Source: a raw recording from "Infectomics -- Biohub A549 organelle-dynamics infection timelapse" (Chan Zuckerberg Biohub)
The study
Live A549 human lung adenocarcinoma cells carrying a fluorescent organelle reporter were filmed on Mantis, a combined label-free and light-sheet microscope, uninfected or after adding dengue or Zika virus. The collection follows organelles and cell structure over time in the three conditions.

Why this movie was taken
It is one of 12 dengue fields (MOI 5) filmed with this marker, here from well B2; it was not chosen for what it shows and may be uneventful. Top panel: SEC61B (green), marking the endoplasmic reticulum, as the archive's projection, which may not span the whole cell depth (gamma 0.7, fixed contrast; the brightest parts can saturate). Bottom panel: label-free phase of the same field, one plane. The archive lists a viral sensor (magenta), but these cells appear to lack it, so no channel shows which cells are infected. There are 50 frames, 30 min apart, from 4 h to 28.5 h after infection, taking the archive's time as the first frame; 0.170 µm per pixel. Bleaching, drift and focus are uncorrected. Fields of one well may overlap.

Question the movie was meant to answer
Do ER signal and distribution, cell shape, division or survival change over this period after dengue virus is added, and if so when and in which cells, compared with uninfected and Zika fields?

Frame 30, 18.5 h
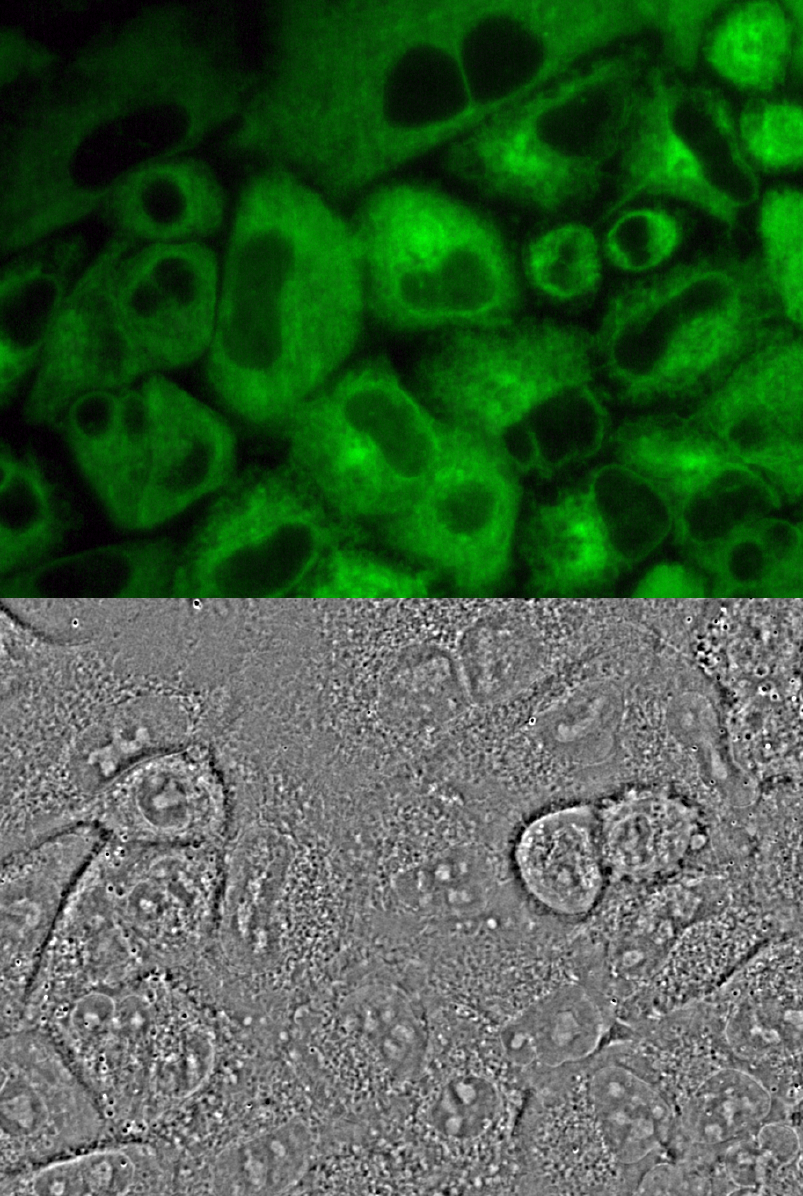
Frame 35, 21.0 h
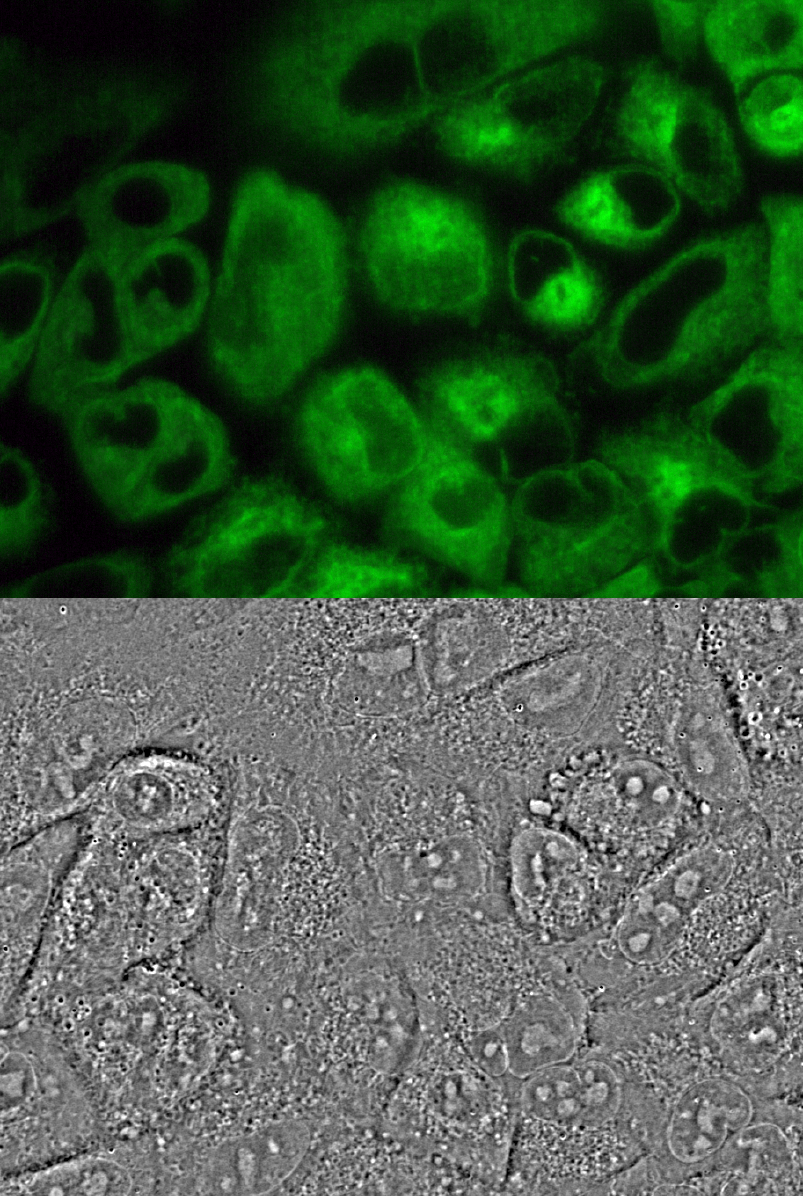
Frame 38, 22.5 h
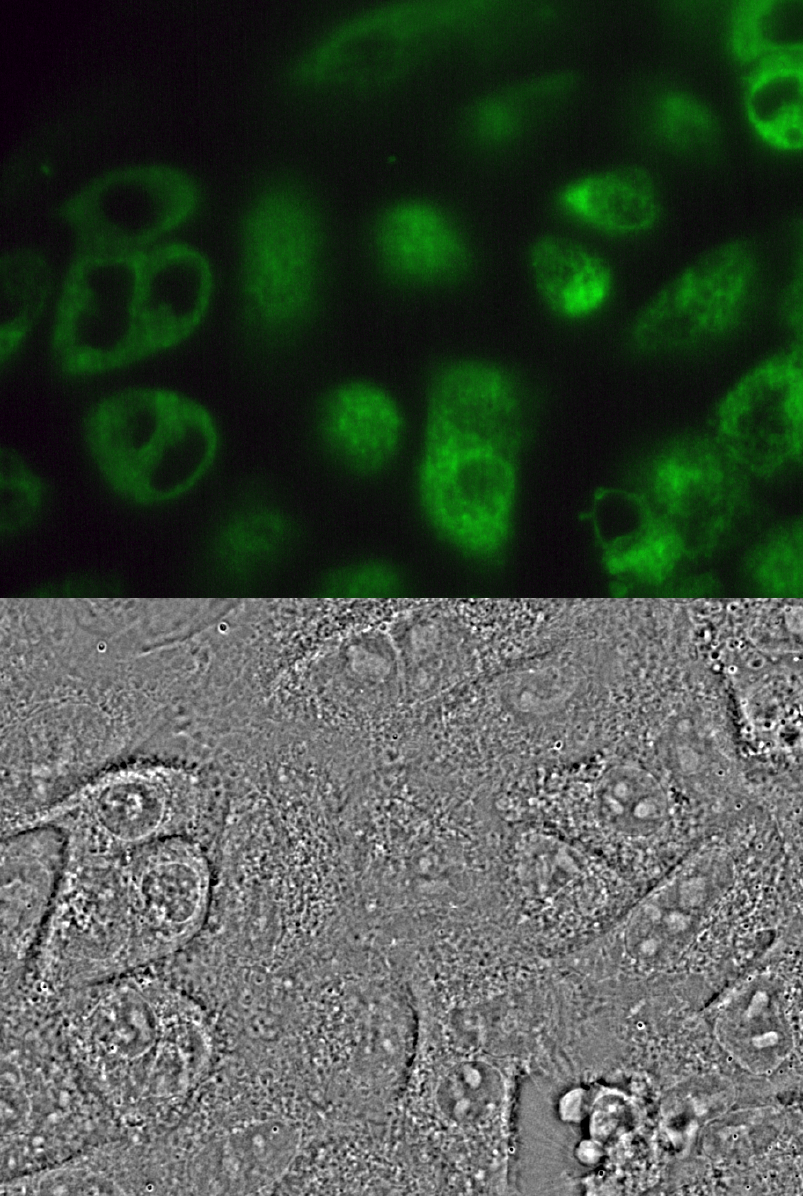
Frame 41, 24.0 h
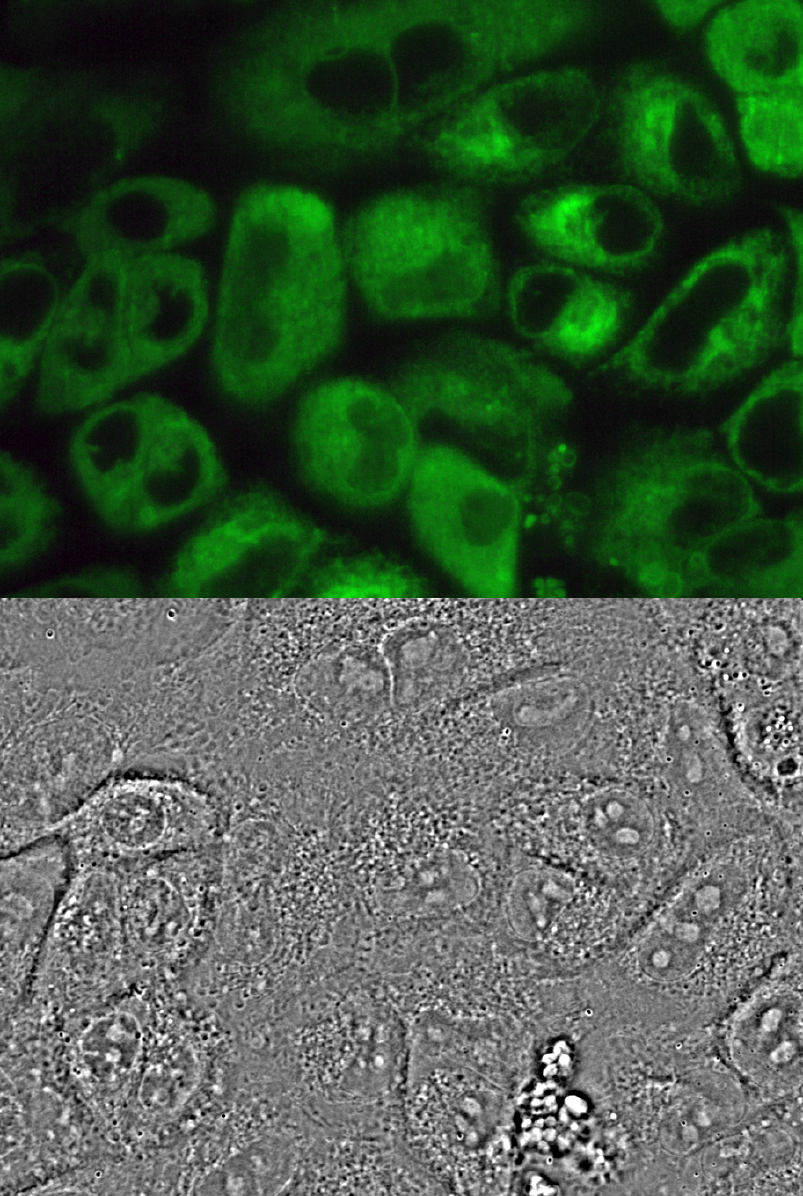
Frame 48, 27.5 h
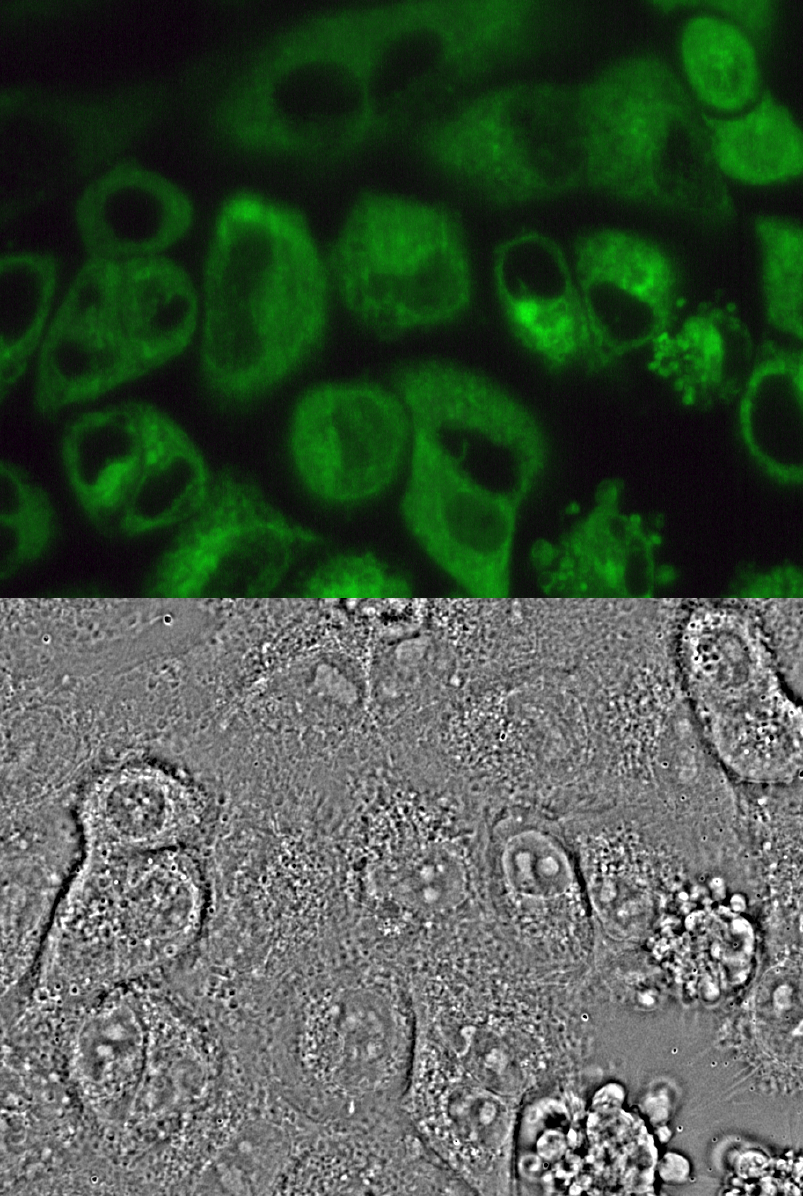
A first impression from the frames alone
Dense juxtanuclear ER disperses about 3 h before apoptotic collapse. Seen: the daughter's bright patch is lost between 19.0 and 19.5 h while the cell stays spread, and it collapses at 22.5 h. The neighbour has a patch at 22.0 h, even ER by 24.0 h, and collapses at 27.5 h. The late daughters keep dense ER in the same frames. Inference: loss of Golgi-centrosome organisation, ER stress, viral remodelling or early caspase activity could come before loss of adhesion. The link is weakened because the micronucleated cell disperses its ER and survives, and the tall cell and the central daughters also lose denser ER after about 15 h without dying.

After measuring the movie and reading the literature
Dense ER suddenly spreads out in dengue-exposed cells
In seven cells from three fields filmed after dengue virus was added, a dense clump of endoplasmic reticulum beside the nucleus spread through the still-flat cell, mostly within one 30-minute step; five of these cells later broke apart, 2 to about 12 hours afterwards, and two had not visibly done so when filming ended.

What is missing comes first: no fate-blind scoring, no full z-stack, no infection marker in the B2 wells and no mechanism reporter. Predictive value and cause are therefore untested.

The first reader saw a daughter cell lose its bright juxtanuclear ER between 19.0 and 19.5 h and collapse at 22.5 h, and a neighbour do much the same before 27.5 h. Both are in the pixels. In the daughter the core dims while the surround brightens slightly and the frame mean is flat, and neighbours keep dense ER at that step. The surround gain is small and brief. The neighbour's loss spans a defocused frame. A third dying cell, not listed, lost dense ER about 2 h before collapse.

Another field of the same well gives the clearest cases. Two large spread cells went from centre-weighted ER with a lacy rim to smooth, evenly filled cells within one frame (13.0->13.5 h, 13.5->14.0 h), without rounding. In the first, core had been gaining and periphery losing; the step reversed this, with 15% less whole-cell signal. They collapsed 9.5 h and 2.5 h later.

A detector run on all movies gave six inspected events in five cells in 99 dengue frame pairs, none in 68 uninfected and none in 34 Zika pairs. It missed the original daughter and neighbour, its cut-offs were set after seeing cases, and inspection was not blind. Uninfected cells also have less dense ER to lose. The projection may not span the cell, so movement out of depth remains a rival (about 15%).

Is it a prelude to death? Only in part. Five of seven dispersing cells died, but two were chosen for dying. Among the five the detector found, three died (2.5 h, 9.5 h, and one about 2 h after a second step and 12 h after a first, having recovered between), and two had not visibly died by the end. Of ten deaths inspected, five showed the step, one perhaps, two had long-even ER, two still uneven ER. In C4 the sensor becomes nuclear in most cells over about 8-14 h, and the cell dispersing at 15.5 h appeared among the brightest: one cell only.

Flaviviruses are known to gather ER beside the nucleus (PMC10754076), and in A549 cells a vimentin-caged cluster of WNV/ZIKV vesicles delays apoptosis (PMC13288479), the nearest paper. What is left as new is the abrupt release in single live cells. That it ends such confinement is inference.

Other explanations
1. Early apoptosis programme independent of virus: about 18%. For: five of seven cells died. Against: leads of 2-12 h, one recovery, two cells not dead; no caspase reporter, and no uninfected deaths to compare.
2. Plane, partial projection or flattening: about 15%. For: many shared plane shifts; the projection may not span the cell, so ER moving or flattening out of depth could look like dispersal and would fit the 15% signal loss; f30-34 is more basal. Against: neighbours keep dense ER at the same step, rim gains at that step, and f19-21 in B2b has no shared shift.
3. Ordinary ER or cell-cycle variation: about 13%. For: unequal opportunity in uninfected cells; gradual evening also in dengue cells that lived. Against: 0 events in 68 uninfected pairs, interphase nuclei.
4. Photodamage or overexpression: about 4%; uninfected fields had the same imaging.

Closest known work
Nearest opened: PMC13288479 (passages): WNV/ZIKV in A549; replication vesicles cluster at the MTOC in a vimentin cage, and this aggresome-like state delays apoptosis; HDAC6 knockdown prevents it and brings CHOP earlier. Same: A549, one-sided perinuclear cluster, link to death timing. Differs: other viruses and fixed-cell staining in the passages read; clusters persisted, and late microtubule drugs did not disperse them, which speaks against a simple microtubule-loss reading here.
PMC10754076 (opened in part): live ER in ZIKV; clusters grow, merge and converge by the nucleus; DENV has such compartments too. Same: the preceding gathering. Differs: no later dispersal in the part read, and the searched words for dispersal and death gave no passage.
PMC9640912 (opened in part): live DENV, U2OS; perinuclear ER signal rises over about 20 h and correlates with the protease reporter, whose translocation starts about 8 h. Differs: intensity only, no dispersal or death in the passages read.
PMC12968617 (abstract only): MEK1/2 inhibitors disperse vimentin and impair DENV/ZIKV.
PMC6063967 (abstract only): DNA damage extends tubular ER and promotes apoptosis; no virus.
Left as new: the abrupt loss of dense ER in single live cells with its variable lead to death.

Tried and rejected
Window p97/p30 over whole fields was swamped by nuclei and gaps (median 2.6-7 in every movie) and says nothing. A masked local-CV measure showed no shift to evenness in dengue (CV <0.12 in 0-5% of area everywhere). The circle index is contaminated when a nucleus or gap enters it. Detector hits rejected on inspection: mitotic entry or exit, debris, stripes, dim field corner, focus or plane change, cell shift; 15 of 49 frame pairs per movie were excluded for focus, so events there are missed. Zika deaths and several deaths at field edges were not scored. Picture limit reached: checks returned no images, so fates of the C4 and B2b (740,119) cells rest on earlier montages. No tool calls remained for new tests after the final check.

